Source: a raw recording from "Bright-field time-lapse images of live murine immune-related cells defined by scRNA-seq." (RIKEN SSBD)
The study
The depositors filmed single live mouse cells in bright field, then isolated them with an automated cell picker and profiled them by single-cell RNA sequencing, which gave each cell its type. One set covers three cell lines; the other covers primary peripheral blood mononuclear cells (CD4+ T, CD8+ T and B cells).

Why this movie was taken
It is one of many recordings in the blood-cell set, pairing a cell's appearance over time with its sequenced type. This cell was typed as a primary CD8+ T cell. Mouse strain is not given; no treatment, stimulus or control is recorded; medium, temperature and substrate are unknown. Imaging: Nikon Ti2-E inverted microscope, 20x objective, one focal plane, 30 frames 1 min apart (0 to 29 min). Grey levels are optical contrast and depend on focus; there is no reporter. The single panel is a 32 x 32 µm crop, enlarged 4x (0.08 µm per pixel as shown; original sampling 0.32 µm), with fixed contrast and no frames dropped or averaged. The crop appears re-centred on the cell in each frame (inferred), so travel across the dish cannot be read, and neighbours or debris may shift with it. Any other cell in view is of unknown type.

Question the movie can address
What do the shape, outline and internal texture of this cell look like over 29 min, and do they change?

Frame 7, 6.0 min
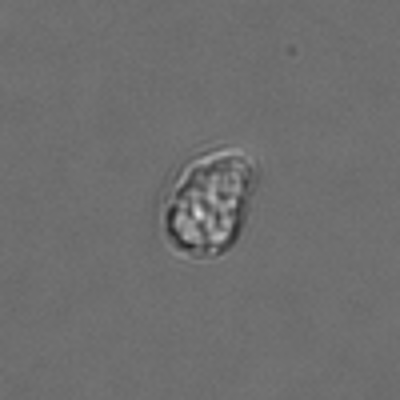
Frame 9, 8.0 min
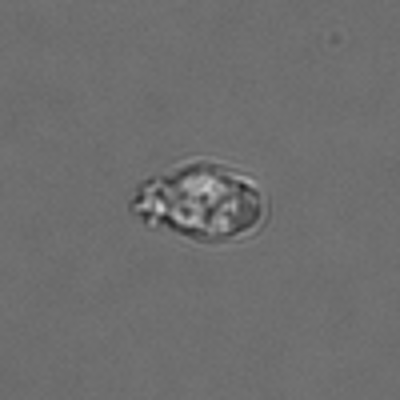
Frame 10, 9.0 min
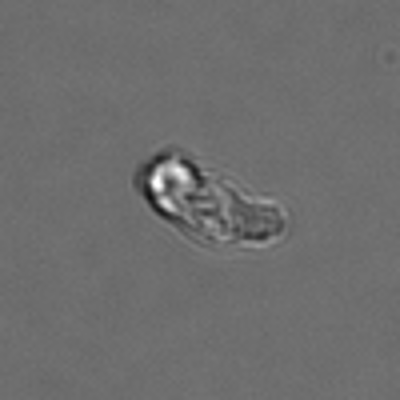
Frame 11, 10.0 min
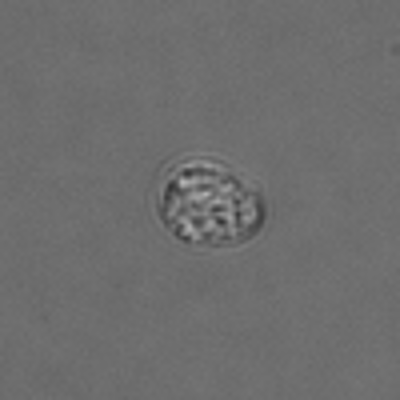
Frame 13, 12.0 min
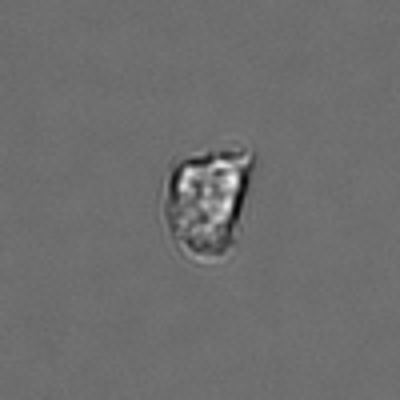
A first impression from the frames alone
A small ragged tuft tends to mark the next front before the cell moves. Seen: after near-round or compact stages, a ragged tuft or fringe often lies on the side that then extends or advances. Examples are the tuft at 3 min before the granular lobe and travel at 5-6 min, the tuft at 7 min before the knobbly front at 8 min, the faint wisp at 14 min before the appendage and travel at 15 min, and the fringe at 27 min before travel at 28-29 min. The match is only partial at 11-12 min, and no lasting advance follows the small bump at 19 min or nub at 21 min. Known: T cells can start a front with small actin ruffles or blebs. Inference: the tuft may be a weak cortical site or early actin patch that commits the cell before symmetry visibly breaks. The notes read several of these tufts as tail remnants at first, and never tested them as a predictor. The 14-15 min case may be drift.

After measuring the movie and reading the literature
Ragged edge often marks a T cell's front
In one mouse CD8+ T cell, a ragged patch of margin lay within 60 degrees of the next minute's movement in 10 of 16 frames, but it agreed about equally with the movement just before (9 of 15), so there is no evidence that it gives advance warning.

What speaks against the claim comes first. In this one cell the tuft does not predict the future better than it matches the past: it lay within 60 degrees of the next step in 10 of 16 ragged frames and of the previous step in 9 of 15, and the difference is indistinguishable from zero at one and two minutes. An automated raggedness angle, blind to travel, was weak: 15 of 28 at one minute (P 0.06), 18 of 27 at two (P 0.03), and less when the tail frames were removed. That detector also failed to find the visible ragged margin in plate2_91, so it neither confirms nor refutes well.

Something is there, though. The crop is re-centred, but the background gives the true path; it matched debris spots within 0.33 um in all 21 steps that could be checked. Re-centring, enlargement and fixed contrast therefore did not create the travel. Halo or focus changes could create a false wisp, most likely at 14 min. The cell moved 15.6 um left and down in 10 min, stayed near one place from 16 to 26 min with a long tail, then moved 6.5 um left. Of the reader's ten tufts, 8 lay within 60 degrees of the next step, but that list was made with later frames in view. Over all ragged frames the two-minute agreement was 13 of 15, the best of 28 time shifts, again with hand angles that were not blind. Front and rear of the outline moved together in 11 of 16, so this is more than a tuft being filled in.

The second CD8+ cell, plate2_91, suggests what the tuft is. Its ragged margin lies opposite a smooth knob and turns with the path, 12 of 15 for the next step and 13 of 14 for the previous one, by hand reading only. In the CD4+ cell plate6_64 one measure favours the next step, but the path is nearly straight and the effect falls to P 0.08 once mean travel is removed. Three mostly round cells give no link and still move 6-8 um/min, so passive drift exists in this set; it may explain 13-15 min.

The simplest account is the ordinary ruffling front of a T cell, already described (PMC2276041). Ruffle identity and cause are untested: there is no marker and one frame per minute. Most tufts are not old tails, since only 4 of 15 lay near the previous rear. The commitment idea rests on 2 of 15 events, at 1 and 3 min, and is not supported. A blind test on reversals in attached cells across the full set is what it needs.

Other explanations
1. Tuft as early commitment site before polarity (reader's inference), about 8%. For: 2 of 15 events (1 and 3 min) have a tuft 138 and 131 deg from the previous step that the cell then follows; 21 min also, but for 0.7 um only; plate6_64's residual favours the next step. Against: next-minus-previous spans zero in main and plate2_91 at 1 and 2 min; at 2 and 19 min the next step went the other way.
2. Chance alignment plus selection of frames, about 12%. For: exhaustive 1-min test P 0.06, blind measure P 0.06, hand angles not blind. Against: 2-min test 13 of 15, rank 1 of 28 shifts.
3. Passive drift or flow, about 10%, likelier at 13-15 min. Mostly round cells move at median 6.4-8.4 um/min down/right; steps at 13 and 14 min are 4-5 um at -68 and -103 deg. Dropping 13-15 min leaves cosine 0.36. A downward drift does not explain leftward or upward steps at 7-8, 11 and 27-28 min.
4. Retraction remnant of the previous rear, about 8% as the main account. 4 of 15 tufts within 60 deg of the previous rear, 9 of 15 of the previous front. The long upward tail at 16-25 min predicts nothing (cosine 0.21, null 0.19).
5. Measurement artefact, about 2%. Spots and registration agree within 0.33 um. Halo and focus changes could make a false wisp, especially at 14 min.

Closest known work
Nearest: PMC2276041 (opened, passages), a review of T-cell migration: broad, dynamic leading edge with small ruffling filopodia and lamellipodia; uropod behind that can anchor the cell. Same: ragged front, tail behind. Differs: 3-D collagen, no per-frame angle test. Left as new: only a count in one unlabelled blood T cell.
PMC5614560 (opened): HL-60 neutrophil-like cells; pseudopods often in the direction of motion, increasing at turns. Differs: cell type, lattice light sheet.
PMC7028084 (opened, passages): mouse CTLs, lamellipodium at the front; Arp3 knockdown gives blebs there. Differs: activated, perturbed cells.
PMC10553818 (opened, passages): pilot-pseudopod steering in HL-60, nearest to the commitment idea; optogenetic.
Not opened: PMC7877599 (abstract), direction memory in Dictyostelium; PMC8173256 (abstract), T-cell shape and changes of trajectory.

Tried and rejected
Outcome-blind raggedness angle (tangential over normal gradient along the rim): run on all six movies; weak in main, wrong site in plate2_91, fires on round cells. Opening residual: catches halo bumps and tail. Largest residual in main (cosine 0.40, P 0.0002) mixes tail and tuft, so not used as support; in plate2_91 it finds the knob and points backwards (-0.61). Registration limited to 90 px failed on fast cells, replaced at a check. Fixed tail direction is a poor filter for plate2_91, whose tail swings. Subtracting a common drift from main rejected: it barely moved net for 10 min, probably attached. Not done: blind scoring by a second reader, the full movie set, seconds-scale or labelled imaging.

